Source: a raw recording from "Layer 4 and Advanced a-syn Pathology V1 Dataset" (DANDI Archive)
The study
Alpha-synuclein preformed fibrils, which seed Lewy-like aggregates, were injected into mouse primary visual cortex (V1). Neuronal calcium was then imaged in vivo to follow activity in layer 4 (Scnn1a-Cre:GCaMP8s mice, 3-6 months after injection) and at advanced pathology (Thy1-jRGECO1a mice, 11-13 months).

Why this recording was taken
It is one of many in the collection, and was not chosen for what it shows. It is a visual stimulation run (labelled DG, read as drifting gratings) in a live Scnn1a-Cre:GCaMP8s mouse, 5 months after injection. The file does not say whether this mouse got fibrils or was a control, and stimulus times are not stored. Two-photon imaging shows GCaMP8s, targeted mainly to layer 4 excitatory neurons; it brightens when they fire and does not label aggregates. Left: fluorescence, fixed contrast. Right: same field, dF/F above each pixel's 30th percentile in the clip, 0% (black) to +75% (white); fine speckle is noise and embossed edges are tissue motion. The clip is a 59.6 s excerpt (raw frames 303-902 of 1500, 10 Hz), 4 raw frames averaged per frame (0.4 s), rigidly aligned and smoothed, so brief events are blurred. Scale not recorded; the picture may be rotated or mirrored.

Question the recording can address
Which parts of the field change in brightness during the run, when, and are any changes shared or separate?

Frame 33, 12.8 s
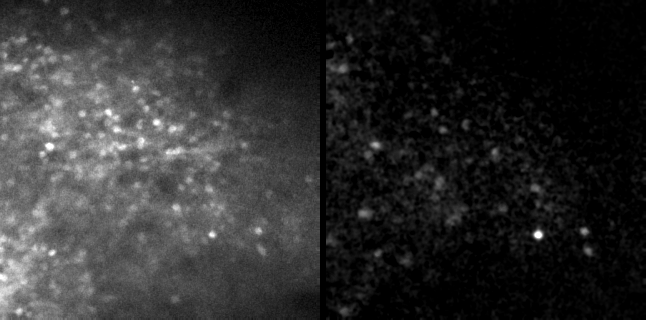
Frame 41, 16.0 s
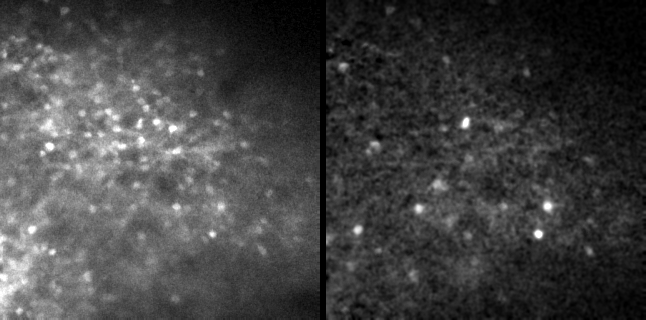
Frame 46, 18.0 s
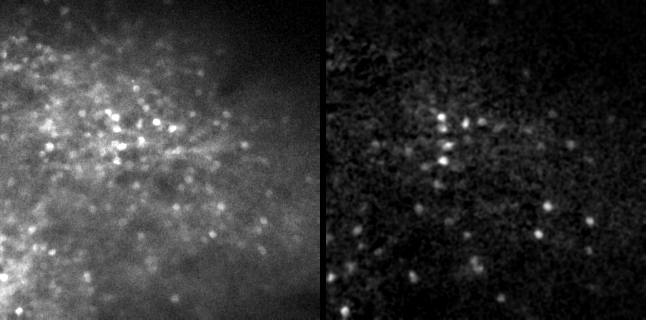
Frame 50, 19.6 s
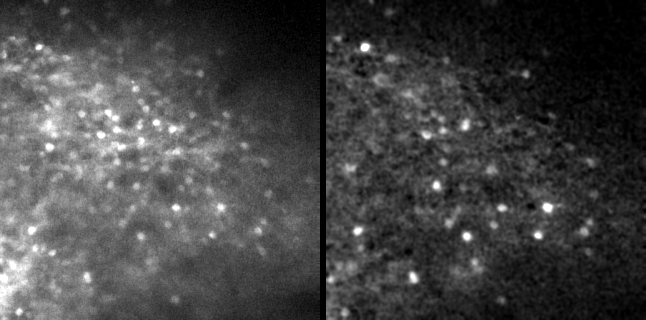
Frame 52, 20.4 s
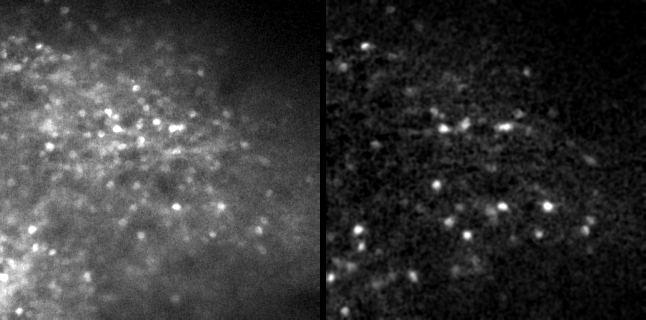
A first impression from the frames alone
The haze forms different local patches at different times. The notes treat the haze mainly as field-wide, but dF/F shows a raised patch in the lower middle at 11.6 s, another right of centre at 13.6 and 38.0 s, and a left-sided rise at 52.4 s before the stronger, wider rise at 52.8 s. A uniform light change should not move a patch of fractional change around. Inference: regional neuropil or afferent activity, perhaps retinotopic, and possibly spreading at 52.4-52.8 s. Tilt or local focus movement remains an alternative, and dim tissue is damped in dF/F.

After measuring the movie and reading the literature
Background glow in visual cortex brightens in patches
Most of the diffuse glow between nerve cells in this mouse's visual cortex brightens and dims all together, but weaker regional differences of a few per cent come and go at different places, in this clip and in all five others checked; whether they are nerve activity or slight depth movement is not settled.

Missing first: there is no depth stack, structural channel or stimulus time, so axial motion, retinotopy and afferent origin cannot be tested, and two tests that could have favoured nerve activity largely failed. Active cells' extra brightening followed neighbouring haze in only 2 of 6 movies, and the local traces lack a fast-rise, slow-decay shape.

What is seen: the haze between cells is mostly one field-wide signal (84% of tile variance). The first reader was right that something regional remains when it is removed. All seven named frames tested exceed a no-local null, but so do 149 of 150 frames, so these differences are continuous rather than special events. The patches are where the reader placed them. The 38.0 s patch is the strongest of its place in the clip, but its frame is also 55% plane-like and 61% row-structured. The left-sided rise at 52.4-52.8 s ranks 15th and 12th. Spreading is not supported: left led in 7 of 12 upstrokes.

Could processing have made it? Rigid alignment, 4-frame averaging, 8-bit display and the excerpt do not create regions that agree between interleaved pixels and persist across frames; the null built from the same noise does not. I did not use the dF/F panel for measurement. Averaging does hide sub-0.4 s timing and within-frame motion, and only 60 s was seen.

Cause: sideways motion has no predictive power (R2 -0.04), though f95 was displaced by about half a pixel. Structureless glow is rejected: quiet bright spots gain contrast with local haze more than matched glow predicts in 6 of 6 movies. They also exceed uniform gain in 6 of 6, with overlapping intervals in most. That leans towards cells and neuropil brightening together, but a small depth change could bring structures into focus, and a tilted plane describes 40% of the residual. My blur control shows that the gain test cannot see focus. I put neuropil activity near 50% and depth or tilt near 34%; the neural cause is inferred.

The pattern occurs in 5 of 5 other movies, six clips from three mice in all, including a spontaneous run. Fibril status is unknown.

Nearest paper opened: PMC5519560, where V1 layer 2/3 neuropil is strongly shared and its correlation falls with distance. What is left as new is only the map-by-map view in layer 4-targeted tissue. No source paper was found. This is a real but ordinary observation.

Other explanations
1) Slight depth or tilt motion in unevenly labelled tissue, about 34%. For: residual scales structures and haze together; plane share 40% here, 29-52% elsewhere, 55% at f96; symmetric traces; at f95 the field had shifted about 0.45-0.5 px with low template correlation (8th percentile), and f133 is at the 11th. Against: no xy-motion prediction overall; compact patches at f30 and f34 are only 14% and 6% plane-like; signed residual vs template correlation rho -0.03 here, but -0.20 and -0.23 in 872 and 838. My blur-injection control did not change the gain test, so that test is blind to focus.
2) Other local optical gain (blood, immersion, window), about 9%. For: scaling near uniform. Against: map correlation is 0.37 by 0.8 s; 6 of 6 bright slopes above uniform gain.
3) Structureless out-of-focus glow, about 3%: bright-spot slope exceeds the matched glow simulation in 6 of 6 movies (1.24 vs 0.00 here).
4) Laser or scan-row flicker, about 3%: row share 0.28, column 0.26; but f96 is 61% row-structured.
5) Noise, display or processing, about 1%: see nulls.

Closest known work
Nearest opened: PMC5519560 (passages), L2/3 mouse V1 neuropil during gratings: noise correlations highly coherent across the field, decaying gently (about 11% at 200 um), brain-state dependent; neuropil patches carry direction information. Same: a dominant shared signal with a distance-dependent local part. Differs: L2/3, OGB/GCaMP6s, trial-based. Left as new: only per-frame maps of the local remainder in Scnn1a-Cre:GCaMP8s tissue, including a spontaneous run.
PMC5955878 (opened, passages): neuropil patches in all V1 layers of stargazer mice; lack of synchrony in seizures; different question.
PMC8643497 (opened, passages): fibril-seeded mice, S1 L2/3 hyperreactivity; neuropil handled as contamination.
PMC9950142 (search result only): neuropil signal correlates with LFP.
PMC7318612 (search result only): z-motion artefacts need a reference volume; supports the main rival.

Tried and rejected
First soma-contrast test gave dark-spot slopes of 1.33-2.86, inflated by shared annulus noise; replaced by split annuli with simulations matched to each movie. With no local signal the estimator is strongly biased (-1.74 bright, 4.49 dark), so slopes mean something only against matched simulations. In-focus neuropil sparing holes: simulation did not match. Excess-soma test: 2 of 6 positive. Spreading: 7 of 12 upstrokes left-first, 5 of 12 not. Blur injection did not move the gain test. Global signal is not pure gain in this movie: bright contrast follows it at 0.43, simulated gain 1.06.

